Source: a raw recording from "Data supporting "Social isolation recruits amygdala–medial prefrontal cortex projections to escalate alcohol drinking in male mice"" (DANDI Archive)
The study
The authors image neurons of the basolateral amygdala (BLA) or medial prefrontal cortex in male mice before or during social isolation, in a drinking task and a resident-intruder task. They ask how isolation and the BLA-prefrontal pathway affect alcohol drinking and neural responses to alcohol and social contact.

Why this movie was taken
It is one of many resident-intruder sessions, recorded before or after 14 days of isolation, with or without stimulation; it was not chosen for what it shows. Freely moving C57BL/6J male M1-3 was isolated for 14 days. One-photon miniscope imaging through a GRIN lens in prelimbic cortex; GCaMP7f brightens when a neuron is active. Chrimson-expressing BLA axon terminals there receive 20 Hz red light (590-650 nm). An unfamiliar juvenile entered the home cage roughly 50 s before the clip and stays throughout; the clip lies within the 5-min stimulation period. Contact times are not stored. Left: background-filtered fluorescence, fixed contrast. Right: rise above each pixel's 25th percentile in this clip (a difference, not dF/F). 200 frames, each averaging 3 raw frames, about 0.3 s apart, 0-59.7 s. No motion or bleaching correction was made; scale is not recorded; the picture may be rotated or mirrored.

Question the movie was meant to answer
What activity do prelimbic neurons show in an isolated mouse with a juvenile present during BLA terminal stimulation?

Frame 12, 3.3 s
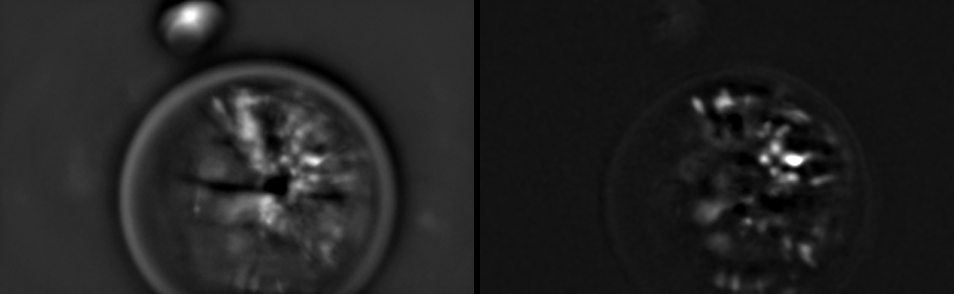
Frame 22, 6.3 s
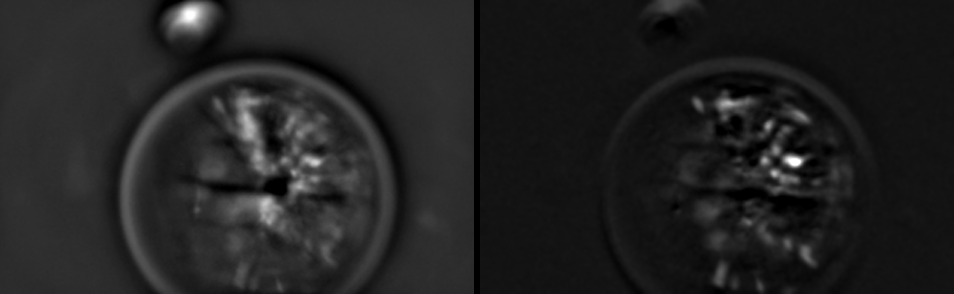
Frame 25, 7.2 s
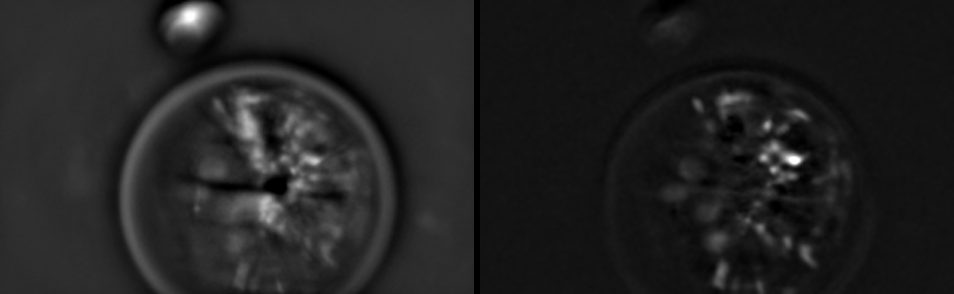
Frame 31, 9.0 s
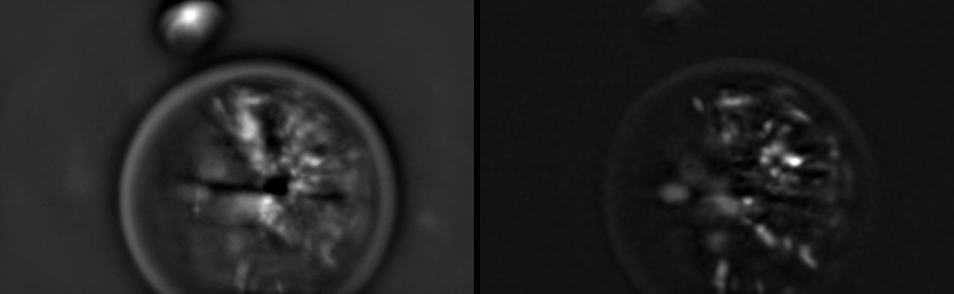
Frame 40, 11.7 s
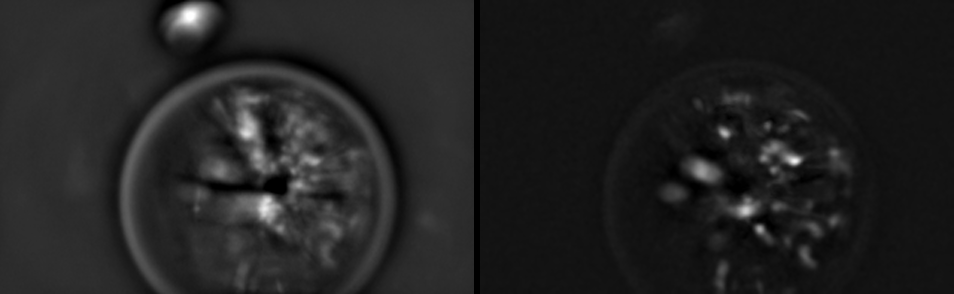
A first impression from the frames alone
A scattered set of sources active at about 3-10 s appears to come back together at about 22-31 s, in a similar order. Seen: sources at matching positions are lit at 3.3-10.2 s, mostly weak or dark at 13.5-20.4 s, and lit again at 21.6-31.5 s. The gap-side small cell and the small cell across the group are bright near 4-5 s and again by 24-27 s. The far-end broad source follows later both times (7-10 s, then 27-31 s). The originally brightest cell does not return with them, so recurrence is partial. The notes treated most later sources as new recruits. Established: cortical ensembles can reactivate with partial membership. Inference: the 22-23 s onset cluster may be a re-expression of an earlier ensemble, giving a lag near 20-23 s, rather than random turnover. Two occurrences matched by eye are weak evidence, and a return of focus to the same plane could relight the same structures.

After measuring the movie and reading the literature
Three separated cortical spots brighten together twice
In one minute of imaging in one mouse's prefrontal cortex, three well-separated bright spots out of 59 lit up together near 2 seconds and again near 25 seconds, but the wider group and the order of lighting did not return, and similar repeat pairings occur in other mice with or without stimulation.

Some decisive tests cannot be run here. Contact times, the rest of the recording, and this mouse's unstimulated session are not available, so what drives the events is untested.

The reader proposed that five prelimbic sources active at about 3-10 s return together at about 22-31 s in a similar order. Three of the five do so, out of 59 candidate sources. The small cell by the dark gap, the small cell across the bright group, and the short elongated source at the upper edge rise together at about 2-3 s, fade slowly, and rise together again at 24-26 s. The rises are tens of times the noise and occupy compact separate footprints. They survive surround subtraction, motion regression and omission of registration. This is the most tightly linked triple in the movie, but the evidence beyond circular shifts is modest, p=0.015-0.042 depending on settings. The clip starts as the first event starts, so its onset is partly cut.

Much of the claim does not hold. The upper-edge source leads in the first event and trails in the second. The far-end source follows both times, with half the size and a shorter delay the second time. The deep patch also brightens at unrelated times. With the triad removed, the two rise images are no more alike than other moments (0.05 against a median of 0.04). The test finds an injected return of half the remaining early bright regions in 35 of 38 trials, but a quarter in only 26 of 38, so a small return could be missed. A simple membership count also finds no excess, but it proved too weak to rely on.

Focus was the reader's worry. Slow sideways drift resembles the triad's time course, and this counts against us. However, it spans about half a pixel, rim and bead sharpness barely change, and neighbouring bright structures decay undisturbed. Averaging and filtering are unlikely to link spots this far apart. Coincidence, or processes of one neuron, cannot be excluded with two events.

Repeated co-rising of distant pairs occurs in 4 of 5 other movies, above chance in 3, including a mouse imaged before isolation and without stimulation. Nothing here points to isolation or terminal stimulation. The simplest reading is a small co-active group recruited twice by some shared input; that cause is inference.

In the passages read, the source paper does not analyse within-session recurrence. The nearest opened work already reports correlated prefrontal groups during social behaviour. This is a modest new case of a known kind.

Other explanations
1. Coincidence of slow transients (about 17%). For: two events, 59 sources, p up to 0.042 at the lightest smoothing. Against: it survives correction over all triples, and 3 of 5 other movies also exceed chance for pairs.

2. Processes of one neuron, or optical cross-talk (about 10%). For: the upper source is elongated and two of three amplitudes repeat closely. Against: 46-102 px apart (roughly 90-200 um if the rim is the 0.5-mm lens, inference); order reverses; fast residuals are not consistently shared (r 0.24, 0.14, -0.27), though residuals are near noise.

3. Return of focus, motion or processing (5-8%). For: slow horizontal rim shift correlates 0.65-0.72 with the triad, rim sharpness 0.34-0.44, and the dark vessel core also differs (6.8, 9.1, 6.9 units in the three periods). Against: that shift spans about 0.5 px; frame-level motion gives at most about 10 levels per px against rises of 36-67; rim and bead sharpness change by 1% or less; neighbours decay straight through; motion regression changes nothing. The right panel's per-pixel baseline cannot cause it, since the left panel was measured. Averaging three frames blurs times by 0.3 s only. The 8-bit band-pass filtering can create local surrounds but is unlikely to link spots 46-102 px apart. Excerpting limits event 1 and the number of events.

4. Ordered re-expression of the original ensemble, as proposed (about 2-3%). Against: order reverses within the triad and the rest does not return.

5. Structure imposed by stimulation. Not testable here. The paper gives 20 Hz and mentions no 20-s cycle; repeated pairs also occur without light.

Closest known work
Nearest: PMC8118626 (opened in passages; Frost, Haggart and Sohal 2021). Microendoscopic prefrontal GCaMP imaging with juveniles; social behaviour increases correlated activity within specific ensembles. Same: region, method, social setting, co-active groups. Different: no isolation or terminal stimulation, no two-event recurrence within a minute. What is left as new is only this instance, a three-source example in an isolated, stimulated mouse.

PMC8376248 (opened in passages): co-active ensembles in visual cortex by circular-shift logic; fewer than half of active neurons active again 5 min later. Same: partial return. Different: area, two-photon, longer times.

PMC12999172 (opened in passages): one-photon mPFC; reactivated co-firing, and replayed sequences after learning but not before. Different: learned task, sub-second sequences.

PMC13540613 (abstract only): reproducible temporal order in mPFC during choice; trial-based.

PMC13633117 and PMC10984017 (source paper and preprint, opened in passages): ensemble overlap across sessions only.

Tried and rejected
- Rim-based registration: rejected. Tissue and rim shifts are opposed (r -0.97), and it doubled residual tissue motion. The authors' prior motion correction may explain this (inference).
- Whole-field similarity: no recurrence peak at a 20-23 s lag; similarity to 3.3-5.7 s rises only from about -0.28 near 23 s to -0.07 at 29 s. With the triad included, the positive rise images correlate 0.32, above the control 95th percentile of 0.28; that small excess disappears (0.05) when the triad is removed.
- Membership count as evidence of no return: downgraded, because its positive control failed (10 injected: 2 of 20 detected; 15 injected: 10 of 20). Replaced by the rise-image test.
- All pairs with two shared onsets (52 against 41 expected, p=0.027): too permissive.
- Best-triple scores in other movies without motion regression: not relied on; in M1-1, M1-2 and M2-2 significance was lost or weakened after regression.
- Rank order of five sources: too few; within-triad reversal used instead.

